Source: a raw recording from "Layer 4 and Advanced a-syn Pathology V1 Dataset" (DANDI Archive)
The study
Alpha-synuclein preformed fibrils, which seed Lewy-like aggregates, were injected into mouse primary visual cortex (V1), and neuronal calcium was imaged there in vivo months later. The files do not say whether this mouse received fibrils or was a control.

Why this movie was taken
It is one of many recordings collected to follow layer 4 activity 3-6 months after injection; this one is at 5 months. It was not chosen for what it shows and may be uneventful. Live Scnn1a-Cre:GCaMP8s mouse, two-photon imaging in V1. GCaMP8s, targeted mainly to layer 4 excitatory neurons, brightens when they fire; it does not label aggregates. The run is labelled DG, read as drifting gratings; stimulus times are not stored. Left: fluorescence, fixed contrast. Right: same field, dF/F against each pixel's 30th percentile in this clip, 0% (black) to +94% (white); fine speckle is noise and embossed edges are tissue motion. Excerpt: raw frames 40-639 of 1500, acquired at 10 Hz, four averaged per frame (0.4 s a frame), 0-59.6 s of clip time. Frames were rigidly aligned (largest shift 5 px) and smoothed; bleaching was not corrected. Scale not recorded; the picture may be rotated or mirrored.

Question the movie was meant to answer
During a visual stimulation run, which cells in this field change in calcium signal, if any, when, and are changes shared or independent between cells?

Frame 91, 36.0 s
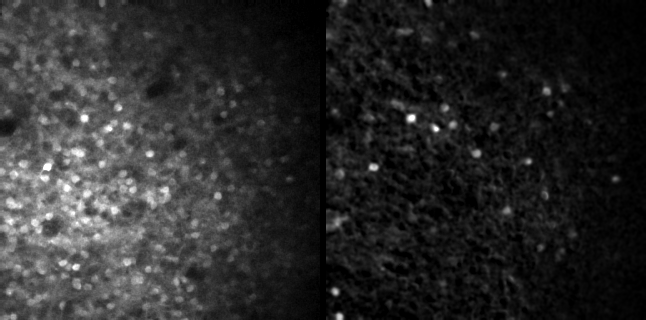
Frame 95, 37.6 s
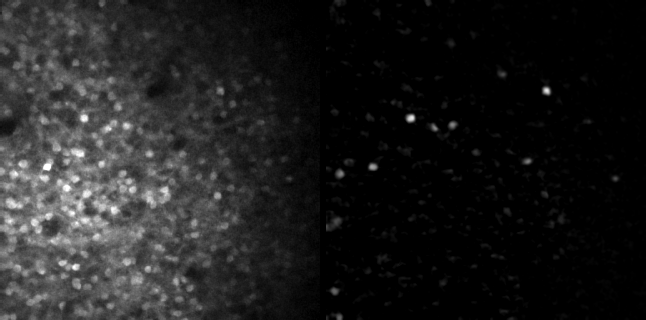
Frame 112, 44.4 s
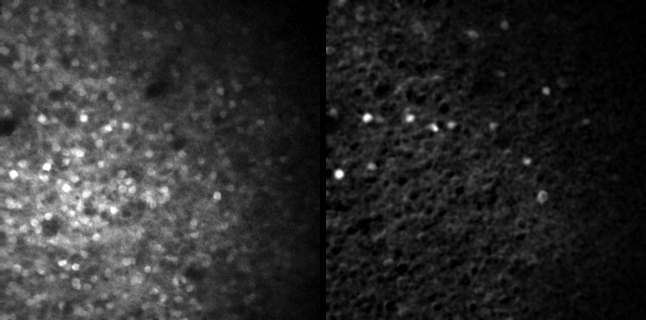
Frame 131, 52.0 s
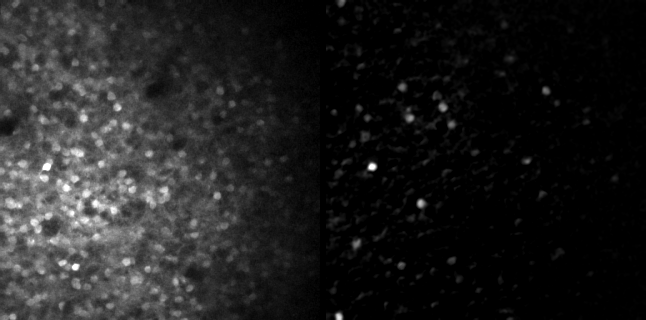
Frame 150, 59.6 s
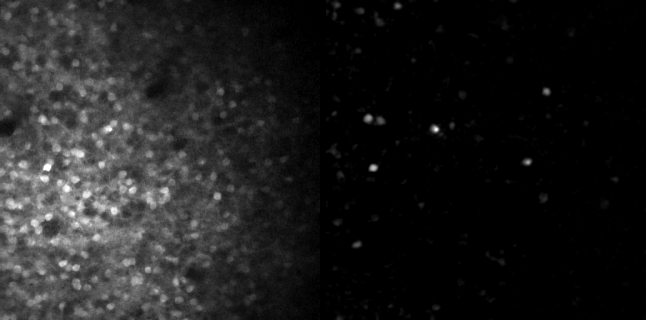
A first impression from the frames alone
Two adjacent layer 4 sources repeatedly exchange dominance. In the sampled frames the lead passes back and forth. The first source is strong at 35.6 s while its neighbour is not evident. They are similar at 37.2-38.8 s, and the neighbour leads at 42.4 s. The first leads at 44.0 s, the neighbour is near the ceiling at 45.6 s with the first almost gone, and only the neighbour is evident at 54.4 s. The first leads again at 56.0 and 59.6 s. The notes describe these changes singly, not as repeated alternation. From established knowledge, nearby layer 4 cells can differ in preferred orientation or phase and share inhibitory interneurons. Inference: alternating stimuli, or competition through shared inhibition, could produce exchange within a common active epoch. They overlap at several times, so exclusion is only partial and chance is not ruled out.

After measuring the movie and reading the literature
Two nearby neurons fire at different times
Two nearby nerve cells in mouse visual cortex take turns being the brighter one, but their timing is simply unrelated, like that of a typical pair in the same field, so there is no good evidence that they silence each other.

What cannot be tested comes first: stimulus times, treatment and 900 of 1500 raw frames are missing, so the cause of the exchange is untested. The exchange itself is real in this one pair. Two separate cell bodies, about 17 display pixels apart with another cell between, are quiet until about 33 s and then flare repeatedly. The small irregular cell A leads around 35, 40, 44 and 56-60 s; B leads around 42 s and from 45 to 55 s. Six lead changes exceed three times trace noise, but only two exceed 0.15 dF/F. Movement and sharpness account for about 15% of the difference.

Is it exchange, or two cells with unrelated timing? Their correlation in the active epoch is 0.05, at the middle of 2701 pairs. Sliding B's trace along A's gives six or more switches in 43 of 56 shifts, although only 146 of 1953 pairs in the field switch that often. The strongest evidence for competition is a residual of about -0.6 after three or more shared components are removed, in both halves. It depends on cell set and component number, and at three components it falls to -0.20, rank 17 of 77 near pairs, once motion and sharpness are regressed out. The pair was also picked because it alternated. Near pairs show no general excess of strong negatives: 5 of 77 near against 84 of 1666 far here, and only one of six movies has any excess, weak and uncorrected. The same test recovered 35 of 60 implanted competing pairs, so widespread strong competition would have shown, rare or weak competition might not.

Each cell's best companions are far away, 97 and 58 px for A and 114 px for B, as in intermixed groups. A 3.97 s component in population rises is top in 4 of 6 movies and among the top three bins in 5 of 6 in a second version, plausibly the grating cycle. A follows it at uncorrected p 0.039; B does not, and in this movie's active epoch cells lock no better to 4.0 s than to 5.0 s. Different grating preference is therefore an inference, not shown.

The record reports no pair result, and no source paper was found. Local diversity of tuning in mouse V1 is established (PMC4974656). Competition among ensembles has published support (PMC10774145; PMC7618320), so it is possible but not shown. Verdict: true observation, unsupported competition reading, ordinary.

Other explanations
1. Local competition through shared inhibition, about 0.07.
For: after removing 3-6 components the A-B residual is -0.55 to -0.69 with the main cell set (shift p about 0.00, lowest 0.1-0.5% of pairs), in both halves at k=3 (-0.47, -0.69), and with no or distant neuropil correction.
Against: near 0 for k=0-2 with neuropil correction; -0.22 at k=3 with the 25-cell set. After regressing motion and sharpness from all traces the k=3 residual is -0.20, rank 17 of 77 near pairs and 383 of 1891 overall (other k not repeated). The pair was chosen for alternating; the near-pair minimum (-0.60) matches the expected minimum of 77 far pairs (-0.56; 5-95% -0.70 to -0.43). Pairs below -0.4: near 5 of 77, far 84 of 1666, p 0.37.
Power: implanted competition in 10 near pairs per movie was found in 35 of 60 (6, 6, 4, 6, 7, 6), 2 of which were already below threshold. The test would see widespread strong competition but not rare or weak cases.
2. Chance timing with no tuning difference, about 0.3; not separable without stimulus times.
3. Tissue movement: small contributor to the residual (above), not the cause of the exchange (85% of variance kept). One cell in two parts: under 0.02.
4. Neuropil or halo cross-subtraction: under 0.05, uncorrected traces behave similarly.
5. Fibril pathology: untestable, treatment unknown.

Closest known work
Nearest: PMC4974656 (opened, excerpts). Mouse V1 tuning similarity falls with distance (length constant about 40 um) despite substantial local diversity. Same: nearby cells can differ. Differs: known stimuli, measured tuning, population result. Nothing general is left as new here; only one example pair in layer 4 without stimulus times.
PMC7092962 (opened, excerpts): around 90% of V1 layer 4 neurons respond to gratings. Same layer and stimulus; no pair alternation in passages read.
PMC10774145 (opened, excerpts): photostimulated V1 ensembles suppress cells beyond 30 um, with mixed effects closer. Causal, unlike this.
PMC7618320 (opened, excerpts): layer 2/3 PV inhibition is tuned, which the authors say supports competition between ensembles. Makes competition possible; different layer.
PMC8643497 (opened, excerpts): striatal fibril seeding raises pairwise correlation during whisking in S1. Different region and effect.
PMC6971207 (opened, excerpts): Scnn1a layer 4 grating responses; no neighbour competition in passages read.

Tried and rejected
Motion, focus and one-cell-in-two-parts as cause of the exchange. Neuropil cross-subtraction. Lagged exchange: -0.08 to 0.24 within 8 frames; -0.35 and -0.43 at lags 11 and 12 on a short window. Event-rise correlation -0.06, shift p 0.46. Trial-binned correlation on the inferred 4 s grid changes sign with bin phase (0.28, -0.16), so uninformative. Same field elsewhere: not found. Near-pair excess of strong negatives: not found overall. Individual windows were higher near than far (this movie 7.8% vs 5.5% at k=5; rec_16238928 late window 9.3% vs 4.0%; rec_16238814 late window 7.1% vs 3.2%; rec_16238843 6.1% vs 3.4%), but in the permutation test only rec_16238814 at k=5 passed 0.05 uncorrected.

